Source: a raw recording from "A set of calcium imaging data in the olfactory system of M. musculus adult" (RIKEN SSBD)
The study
In vivo two-photon GCaMP imaging of the adult mouse olfactory system (sensory neuron cell bodies, their axon terminals in glomeruli, and mitral/tufted cells), comparing activity during nasal airflow and during odors at several dilutions.

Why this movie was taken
It is one of many odor trials, scanned as a narrow strip at about 28 Hz to follow single sniff cycles. A living, tracheotomized mouse gets artificial sniffing (one cycle per 0.6 s, inferred) and butyric acid 1:100 (inferred from the file label) for 12 s. Onset at about 55 s is inferred from other trials, so odor would end near 67 s; neither time is recorded, and there is no breathing trace. GCaMP3 reports calcium in mitral/tufted cells (dendrites in glomeruli, inferred). Both panels show the same 453 x 24 µm strip. Top: fluorescence in gray. Bottom: dF/F against the 48-53 s mean; black no change, red to yellow to white increase, blue to cyan decrease. Frames are 0.103 s apart, each the mean of 3 scans, covering 48.0-75.8 s of an 81 s recording. No motion or bleaching correction, so drift, focus change or bleaching can mimic signal.

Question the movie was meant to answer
Does fluorescence in the strip change around the odor period or with the sniff cycle, and if so where, when and in which direction?

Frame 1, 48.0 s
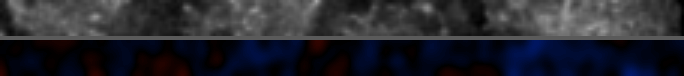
The mitral and tufted cells, the output neurons of the olfactory bulb, are near their resting calcium level. Their GCaMP3 fluorescence outlines several neuropil patches separated by darker gaps. The patches are tens of micrometres to over 100 µm long, so they are probably glomeruli where apical dendrites branch into tufts, with the gaps holding unlabelled periglomerular cells, glia or vessels. The fine bright grains are probably dendrite segments.

Each glomerulus normally collects axons from sensory neurons expressing one odorant receptor. Those axons release glutamate onto the tufts, while local interneurons inhibit both the axon terminals and the tufts. Calcium can therefore rise with excitation or fall when ongoing activity is suppressed. Airflow alone can also drive some glomeruli, because many sensory neurons respond to mechanical force, so artificial sniffing may already impose a rhythm before butyric acid arrives.

At this moment dF/F is weak and mixed, with small increases scattered among shallow decreases; the broadest decrease lies over the large patch at one end. This frame falls inside the baseline window, so these deviations could be a phase of the sniff cycle, spontaneous activity, noise or slight drift. A single frame cannot separate them. The test is whether individual glomeruli later depart from this level together, in step with sniffs or odor.

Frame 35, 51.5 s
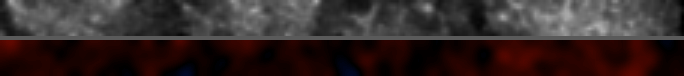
The mitral and tufted cells already pulse with the inferred artificial sniff, before odor. Calcium rises and falls in all four patches about every 0.6 s, with peaks near 48.4, 49.0, 49.6, 50.2, 50.8 and 51.4 s, and 51.5 s catches them just past the last peak. The swing is about 7% either side of rest in the first patch and the near side of the large end patch, about 4-5% in the second and central patches, and only 2-3% in the weakly labelled gaps.

Such a regular beat probably comes from airflow bending mechanosensitive sensory neurons, whose axons then release glutamate onto the tufts. In other work on anesthetized or awake rodents, airflow drove sensory axons in about half of all glomeruli and mitral dendrites in about 80% (PMC13116878). Unequal swings between patches fit receptor-specific airflow sensitivity. The patches also differ slightly in timing: near 49.7 s the first patch has already fallen below rest while the large end patch is still above it.

The tissue shifts sideways by less than 0.1 µm per cycle, which is too little to explain the beat. Slight in-and-out focus movement remains possible, because some dark gaps brighten weakly too. Any odor response must exceed this baseline rhythm.

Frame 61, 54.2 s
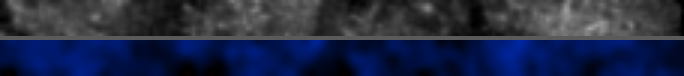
The mitral and tufted cells keep pulsing at the sniff rate, still before the inferred odor onset, and 54.2 s is the trough of one cycle. All four patches peak near 52.0, 52.6, 53.2 and 53.8 s and bottom near 51.7, 52.4, 52.9, 53.5 and 54.1-54.2 s. In this trough the large end patch is about 7-11% below rest, the first patch about 9% and the other two about 6-7%.

One cycle of about 0.6 s contains both the rise and the fall, so these dips are the low phase of rhythmic airflow drive, perhaps deepened by periglomerular inhibition, rather than odor suppression. Swings stay larger in the labelled patches than in the gaps, which favours a neuropil signal, although in-and-out focus movement could still add to them.

The rhythm rides on a slow sag: averaged over whole cycles, the patches have been losing roughly 0.3-0.9% of their resting fluorescence per second since the movie began. Slow bleaching, focus drift or easing tonic drive could each cause that, so a late low of a few percent would not by itself show inhibition.

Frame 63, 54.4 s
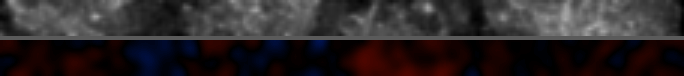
The mitral and tufted cells leave the shared trough within about 0.2 s, returning to or slightly above resting calcium before the inferred odor onset. The decrease is already shallower at 54.3 s, when parts of the central dendrites cross baseline first; by 54.4 s those dendrites show the broadest increase, while the first and large end patches are weakly above or near rest. The second patch and the gap before it remain mixed.

Such a quick reversal, about a third of a sniff cycle, fits the rising phase of airflow-driven input: sensory axons probably release glutamate onto the tufts and calcium enters the dendrites. It makes lasting suppression unlikely. The central lead could mean earlier or stronger sensory drive to that glomerulus, but one cycle cannot establish this. The increase also covers dark spaces among the central dendrites, and a thin process there looks more distinct, so a small pulsatile focus shift remains a serious alternative.

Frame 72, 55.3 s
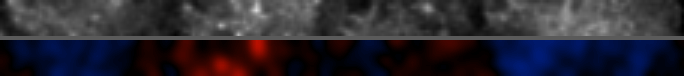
The second glomerulus breaks away from the shared rhythm, with mitral/tufted calcium rising there while the first and large end patches are in their usual sniff trough. Until then the patches swing together: a strip-wide low at 54.7-54.8 s follows the one at 54.2 s, and a weaker, patchier rise at 55.0 s follows the one at 54.4 s. That spacing of about 0.6 s matches the inferred sniff cycle. GCaMP3 can follow such swings: in beating heart muscle cells its signal decays in about 0.22 s (PMC4630588), so the drops do not require tissue movement. The central dendrites do not lead the 55.0 s rise, which weakens the earlier idea that they receive earlier drive.

At 55.3 s several small grains in the second patch brighten sharply, by 15-20%, having been near rest at 55.2 s. Such local brightening beside dimmer neighbours argues against a uniform focus change. Close to the inferred odor onset, it may be receptor-specific glutamate input exciting individual tufts, but spontaneous activity remains possible until the rise persists or recurs.

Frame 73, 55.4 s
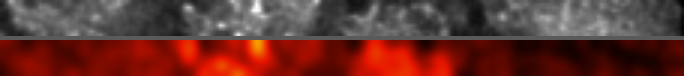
The mitral and tufted cells of two glomeruli are now strongly excited, probably by the first butyric acid to reach the sensory neurons. The second glomerulus, which began rising at 55.3 s, climbs to about 25% above rest, with its brightest grains leading at 35-45%. The central dendrites, near rest 0.1 s ago, reach the same average level, though part of their field lags. This exceeds the earlier shared swings and strengthens the case for odor over chance activity in a few tufts.

Receptor-matched axons probably release glutamate in a burst, and depolarized tufts admit calcium through NMDA receptors and voltage-gated channels. The central glomerulus has caught up within one frame, so its delay behind the second is less than 0.1 s and too short to interpret from one sniff.

The first and large end patches also flip from below rest to about 14% and 6-9% above it. They jump by 11-19 points in one frame, mostly faster than any rise in the pre-odor rhythm, so odor is probably beginning to drive them too, on top of the next airflow pulse. The tissue between patches brightens as well, perhaps from out-of-focus dendrites.

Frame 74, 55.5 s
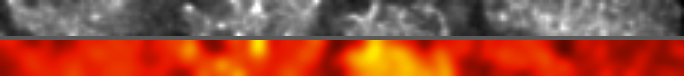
The excitation now spreads to mitral and tufted cells in all four patches, and the central glomerulus overtakes the second. Calcium in the central dendrites climbs to 50-60% above rest, the highest broad level in the strip, while the second patch reaches about 40% and its brightest grains, still climbing at the same pace as their surroundings, stay ahead of it. Starting slightly later therefore did not mean weaker drive: onset time and response size can differ between glomeruli, probably through receptor affinity and local inhibition.

The near side of the large end patch jumps from under 10% to about 32% within 0.1 s, and the first patch reaches a similar level; both now far exceed their airflow swings. The end patch started less than 0.1 s after the central dendrites. At 1:100, butyric acid may recruit less sensitive receptors slightly later. However, some gaps brighten too, so out-of-focus neuropil probably adds to the spread. The far end of the large patch and the gap before the central dendrites rise less, which argues against a uniform brightness change.

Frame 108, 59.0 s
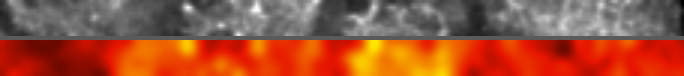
The mitral and tufted cells build their response over the first two or three sniffs, then relax at different rates in different glomeruli, although odor is inferred to continue until about 67 s. The first pulse levels off near 55.7 s; the next sniff lifts every patch to its maximum at about 56.2 s, roughly 115% above rest in the central dendrites and 64-81% elsewhere, and the third at 56.8 s is nearly as high. Each new glutamate volley probably adds calcium before the last has cleared.

The pulse then repeats every 0.6 s on a falling plateau. The frame at 59.0 s is a trough of that rhythm, so its dim first patch overstates the loss. Averaged over a whole sniff, the first patch is still about 30% above rest, the large end patch about 40%, the second about 46% and the central dendrites about 70%. The first patch has lost nearly half of its early response, the central and second glomeruli only about a third.

The decline probably combines sensory neuron adaptation with periglomerular feedback that reduces axonal glutamate release and tuft excitability. Glomeruli with stronger drive may hold out longer. Uneven loss and a stable dendritic pattern argue against bleaching or drift alone. Dim tissue beside the first patch also stays elevated, perhaps from out-of-focus dendrites of a different glomerulus.

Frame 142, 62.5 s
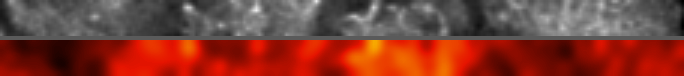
The mitral and tufted cells keep losing calcium while odor is inferred to continue, but the decline is now slow and preserves the ranking between glomeruli. Sniff pulses continue every 0.6 s on top of it, and 62.5 s lies close to a trough. From 59.0 to 62.5 s the average over a whole sniff falls from about 70 to 49% above rest in the central dendrites, from 46 to 32% in the second glomerulus, from about 39 to 20% in the large end patch and from 30 to 16% in the first patch.

The first patch therefore fades most but has not returned to baseline: its low near 61.3 s is a trough at about 9%, and it is back to 28% at the next peak. In the second patch a few grains outlast the tissue around them.

This fits sensory neuron adaptation plus presynaptic inhibition, with every glomerulus probably still receiving some glutamate on each sniff. In other anesthetized mice, loss of glomerular responses after a 30 s odor was traced mainly to adapting sensory neurons (PMC4585128). The dim tissue between the first two patches also stays elevated, which supports out-of-focus responsive dendrites, though its low resting fluorescence inflates dF/F.

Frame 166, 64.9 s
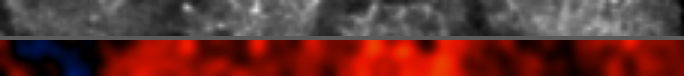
The mitral and tufted cells still carry a sustained odor-period response with sniff pulses on top, so the weaker signal at 64.9 s is a trough rather than odor ending. Every patch pulses about every 0.6 s, with peaks near 62.8, 63.4, 64.0 and 64.6 s and troughs near 63.2, 63.7, 64.3 and 64.9 s. In the central dendrites calcium swings between roughly 30% and 52-56% above rest.

They stay raised even in the troughs, probably because each glutamate input arrives before calcium has recovered from the last, and their peaks have almost stopped shrinking. The large end patch falls to about 7-14% above rest in each trough.

The first patch averages only about 8% above rest by now, and in its troughs small areas dip below baseline, from about 63.1 s onward, widening to nearly half of the patch at 64.9 s before each recovery. Its swing of about 12 points is close to its airflow swing before odor. The odor drive there may thus be nearly gone, leaving mostly the airflow rhythm; periglomerular inhibition may deepen the troughs, but lasting suppression is not shown.

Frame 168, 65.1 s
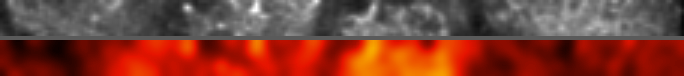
The mitral and tufted cells start a new cycle of excitation late in the inferred odor period, and the glomeruli do not rise equally. At 65.0 s the central dendrites and one bright grain in the second glomerulus are already climbing, while the large end patch is still at or slightly below its trough. By 65.1 s the central dendrites gain most, to about 46% above rest, the second patch brightens more broadly, and the large end patch is only about 15% above rest. The first patch loses its below-baseline zone within 0.2 s, so that dip was a cycle trough, not lasting suppression.

This is the rising limb of the 0.6 s sniff cycle. Each inhalation probably still triggers glutamate release from butyric acid-sensitive axons, adding calcium to the tufts that kept the most. Some weakly labelled tissue brightens too, so out-of-focus signal or movement may contribute, but a uniform shift would not explain the central glomerulus's larger gain or the end patch's delay.

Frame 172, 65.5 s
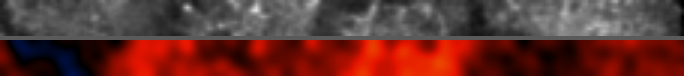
The mitral and tufted cells complete one sniff cycle of excitation and recovery, from the trough at 64.9 s to another at 65.5 s.

The central dendrites peak at 65.2 s, about 51% above rest, whereas the large end patch peaks around 65.3 s, after its later start. That delay probably reflects weaker or slower sensory drive, though it spans at most one frame. Calcium then falls within about 0.3 s: the near side of the end patch comes to about 7% above rest, while the central glomerulus stays near 30%, so its tufts probably retain calcium from one sniff to the next. Falls of this speed are within reach of GCaMP3, whose decay is about 0.22 s in beating heart muscle cells (PMC4630588), so they need no tissue movement to explain them.

The first patch rises by about 13 points and returns almost to rest, with a local zone slightly below it. That swing is the size of its airflow rhythm before odor, so airflow may supply most of it now that the odor response has faded; feedback inhibition could deepen the low. The dim tissue beside it falls by a smaller share and stays well raised, which argues against a uniform brightness change.

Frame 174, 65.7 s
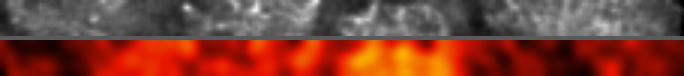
The mitral and tufted cells begin another excitation cycle, and the order across glomeruli repeats that of one sniff earlier. At 65.6 s the central dendrites and a few grains in the second glomerulus rise slightly, while the near side of the large end patch stays at its trough. By 65.7 s the central dendrites jump well above their neighbours, but most of the end patch has barely responded.

Seeing this delay twice makes it less likely to be noise and supports weaker or slower sensory drive there. The central tufts probably add each new glutamate-driven calcium pulse to what remains from the last.

The second glomerulus also rises along its border with the central gap, though only at 65.7 s. Its tufts may be driven unevenly, but movement at that sharp edge could mimic this. The first patch again loses its below-baseline zone within 0.2 s, so its dips still look like sniff-phase troughs, with inhibition or movement both possible.

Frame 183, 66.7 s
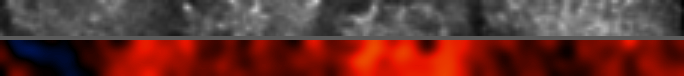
The mitral and tufted cells complete two more sniff cycles with odor presumably still present, and the central glomerulus again carries the strongest response. Its dendrites peak at 65.8 s and again, slightly lower, at 66.4 s, about 50% above rest, with a trough near 66.2 s and another forming at 66.7 s. They stay about 30% above rest even then, so their tufts probably still receive glutamate on each sniff, with only slowly weakening drive. The large end patch is still near its lowest at 66.3 s, especially on its far side, when the central dendrites have begun to rise, which repeats its slight lag.

The central dendrites look softer in both troughs, but this is about what the loss of calcium contrast predicts, and the tissue moves sideways by less than 0.1 µm per sniff. Movement therefore probably adds little to these falls, though a small focus shift cannot be ruled out.

The first patch dips below baseline locally in both troughs, over a similar share of its area, yet averages about 7% above rest across a sniff. Its troughs are not clearly deepening, so growing inhibition is not shown.

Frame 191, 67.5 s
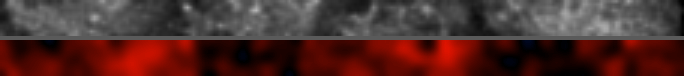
The mitral and tufted cells fire one more strong sniff-locked pulse, then fall to an unusually low level in the central glomerulus, around the inferred odor end. After a trough at 66.8 s, the central dendrites rise sharply by 67.0 s, hold that level at 67.1 s and begin to recover at 67.2 s, still 0.6 s per cycle. The bright grains of the second glomerulus follow the same course, so both probably still received glutamate on that sniff.

By 67.5 s the central signal is about 15% above rest, well under the 25% of the 66.8 s trough, and much of the second and large end patches is near baseline. On the sniff rhythm the central dendrites should have turned upward by now, but they are still falling. Sensory drive may be ending as odor clears, leaving less calcium to carry over. The fall is smooth and the dendrites fade only as much as their signal does, so movement is not needed to explain it.

The first patch instead turns up on schedule, from about 2% at 67.3 s to 11% at 67.5 s, so airflow probably continues. That opposite change argues against uniform dimming.

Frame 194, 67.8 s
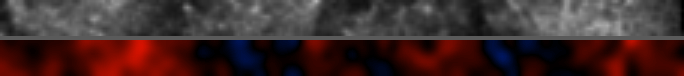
The mitral and tufted cells of the central glomerulus miss their next sniff-locked pulse, the clearest sign so far that butyric acid drive is ending. On the 0.6 s rhythm, a peak was due around 67.6-67.7 s. Instead, calcium in the central dendrites falls fastest from 67.5 to 67.6 s, then more slowly, until by 67.8 s much of the field is near rest, with a small zone below it. Receptor-matched axons have probably stopped releasing enough glutamate to offset calcium clearance.

The second glomerulus rises only faintly at 67.6 s, then dips below baseline in places by 67.8 s, as does the near side of the large end patch. Inhibition outlasting excitation could cause this, but these dips are no deeper than pre-odor troughs.

The first patch and the dim tissue beside it rise through 67.6-67.7 s and then weaken, so airflow or its movement probably still sets a rhythm. That opposite course argues against uniform dimming.

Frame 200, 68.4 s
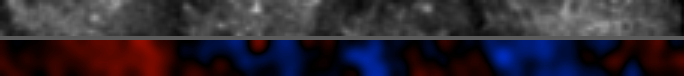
The mitral and tufted cells now divide into two groups. Those of the first patch keep following the sniff rhythm well above rest, while those of the other three glomeruli sit near or below resting calcium. The first patch falls close to rest at 67.9-68.0 s, rises to a peak of about 17% at 68.2 s, about 0.6 s after its last, and is fading by 68.4 s. That swing is as large as before odor, so airflow and its drive to this glomerulus continue, and the lateral inhibition I suspected during odor may be lifting there.

The central dendrites show no matching pulse, although they swung with the first patch before odor. Tissue movement on the sniff should still shake both, so this selective loss favours a neural rhythm. A below-baseline zone on their side nearer the second glomerulus deepens to 68.4 s and persists, as do dips across the second patch and the near side of the large end patch. Lasting a full cycle, these now look more like post-odor suppression than sniff troughs; periglomerular inhibition, adapted sensory axons or after-hyperpolarization could each cause it.

One grain in the second glomerulus brightens at 68.1-68.2 s and fades by 68.4 s in step with the first patch, with a much weaker pulse around it, so some airflow drive probably remains there too.

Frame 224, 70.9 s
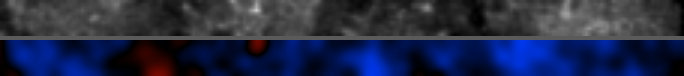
Mitral and tufted calcium settles below its pre-odor level across most of the strip, while the sniff rhythm survives in some glomeruli and not in the central one. The first patch still peaks at 68.8, 69.4, 70.1 and 70.6 s, with weaker pulses in the second glomerulus, its bright grain and the large end patch. The central dendrites stay almost flat, varying by about 1% where they swung by about 4% before odor. Their airflow drive has therefore probably been lost, as expected if the sensory neurons most excited by butyric acid are adapted; inhibition of their axons or tufts could do the same. Movement of the tissue would not spare one glomerulus so cleanly.

The first patch sinks cycle by cycle, its peaks falling from about 9% above rest to 1% and its troughs reaching about 9% below by 70.9 s. The low zones in the central glomerulus, about 13% below rest on the side nearer the second, and in the near side of the end patch, about 15%, persist through every cycle and broaden.

Suppression or reduced tonic drive could explain these lows. The slow sag already present before odor would, if it simply continued, reach a similar depth, so bleaching or focus drift cannot be excluded, although the dim tissue and one grain stay raised.

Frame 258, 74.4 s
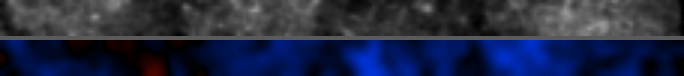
Mitral and tufted calcium stays below its pre-odor level across most of the strip. In the central glomerulus the side nearer the second one is flat at about 13% below rest, while its far side sinks from about 7 to 9-10% below, so the low spreads within that glomerulus rather than deepening. The second patch also sinks by a few percent, whereas the near side of the large end patch becomes slightly less low. Such mixed directions weaken ongoing bleaching or drift as the sole cause, but a lasting focus offset could still look similar.

The first patch, the second glomerulus and the end patch keep pulsing about every 0.6 s, by roughly 5% in the first patch and 2-3% in the others. The first patch's lows at 71.5 and 73.3 s and its milder level at 74.4 s are phases of that rhythm, not recovery; its sniff average stays about 5-7% below rest. The central dendrites remain nearly flat, which fits airflow drive still missing there. Adapted sensory axons or periglomerular inhibition may be holding it down longest where odor excitation was strong.

The bright grain in the second glomerulus pulses with the sniff but its peaks fade from about 16% to near rest. The dim tissue beside the first patch averages close to rest by 74.4 s, with a small raised core.

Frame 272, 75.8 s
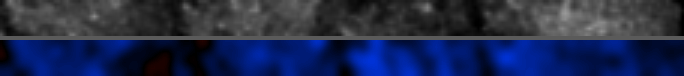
Mitral and tufted calcium ends the movie below its pre-odor level across nearly the whole strip, with no recovery about 9 s after the inferred odor end. The central glomerulus holds its deepest zone, about 13-15% below rest, on the side nearer the second glomerulus, and the rest of its dendrites lie about 9-12% below. The same low follows butyric acid in three other trials of this field, including two with little or no central decline before odor, and each trial starts from a similar resting level. Bleaching that builds up from trial to trial is thus unlikely; lasting inhibition or adapted sensory axons remain plausible, and within-trial bleaching or a focus offset is less likely but not excluded.

The first patch keeps the sniff rhythm to the end, with peaks near 74.8 and 75.3 s and troughs near 74.6, 75.1 and 75.7 s, about 0.5-0.6 s apart. Its highs now barely reach rest and its lows fall 10-15% below. The second and large end patches pulse weakly in step. The central dendrites hardly move, so airflow still reaches the nose but probably no longer excites this glomerulus. The dim tissue beside the first patch is now near its resting level on average, with a small raised core.

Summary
Mitral and tufted cells receive glutamate in glomeruli from receptor-matched sensory axons, and local interneurons restrain both partners. GCaMP3 reports the resulting calcium in four patches, probably separate glomeruli (the largest, about 130 µm long, may hold two). From the first frames all patches pulse every 0.6 s, by about 4-7% of rest, probably through airflow drive. Bright grains of the second glomerulus rise first at 55.3 s, the central one follows by 55.4 s and all four are well raised by 55.5 s. The response builds over the next sniffs to a maximum near 56.2 s, about 115% in the central dendrites and 64-81% elsewhere. Sniff pulses then ride on a plateau that declines unevenly: by 67 s the cycle average is about 37% in the central dendrites but only 6% in the first patch. The central glomerulus misses its next pulse at 67.6-67.8 s, probably because odor drive has ended, while the first patch still pulses on schedule. Calcium then settles below its starting level across most of the strip until 75.8 s, and the central glomerulus loses its sniff rhythm while the first patch keeps it. Adaptation and inhibition could explain this but were not measured.

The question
The movie answers most of it. Calcium clearly rises around the inferred odor period: 55.4 s shows uneven onset, 65.1 s sustained central excitation, and 67.5 s its collapse. The increase is largest and best sustained in the central glomerulus, and fades most in the first. A 0.6 s rhythm is present before, during and after odor, although without a breathing trace its link to sniffing is inferred. Movement is probably a minor part of it: sideways shifts are under 0.1 µm, within-cycle falls are slower than the decay after the last pulse, and the rhythm vanishes from the central glomerulus alone after odor. The late decrease (75.8 s) recurs in three other trials of this field, which start from similar resting levels, so cumulative bleaching is unlikely. A slow pre-odor sag in this trial leaves some within-trial bleaching or focus drift possible. Those trials repeat the onset near 55.3-55.6 s, the plateau and the end near 67 s, which strengthens the odor reading, but valve times and blank trials are missing.

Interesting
1. During odor the large end patch lags the central glomerulus by about 0.04-0.06 s in every sniff, less than one frame, and starts later at onset (for example 65.0-65.3 and 65.6-65.7 s). The other trials show the same lag (0.035-0.07 s), and it is absent before odor. Weaker or slower receptor drive could delay it. Confidence in the lag is high, in the cause low. Unaveraged 28 Hz scans aligned to airflow, across dilutions, would test this.

2. The first patch loses most of its odor response but keeps airflow-sized pulses, with small areas dipping below baseline in late-odor troughs, while the central glomerulus holds its plateau. Adaptation or lateral inhibition could separate them. The uneven decline is fairly certain, the mechanism is not. Imaging sensory axon terminals in the same glomeruli, with and without GABA-B blockade, could distinguish them.

3. After odor the central glomerulus, the most strongly excited, sits 10-14% below rest and its sniff swing drops from about 4% to under 1%, for about 8 s without recovery. The other trials show the same loss. Adapted sensory neurons that no longer answer airflow would explain both, as could lasting inhibition. Confidence in the loss is high, in the cause low. Stopping the airflow, imaging the axon terminals and adding a calcium-insensitive reference fluorophore would separate these.

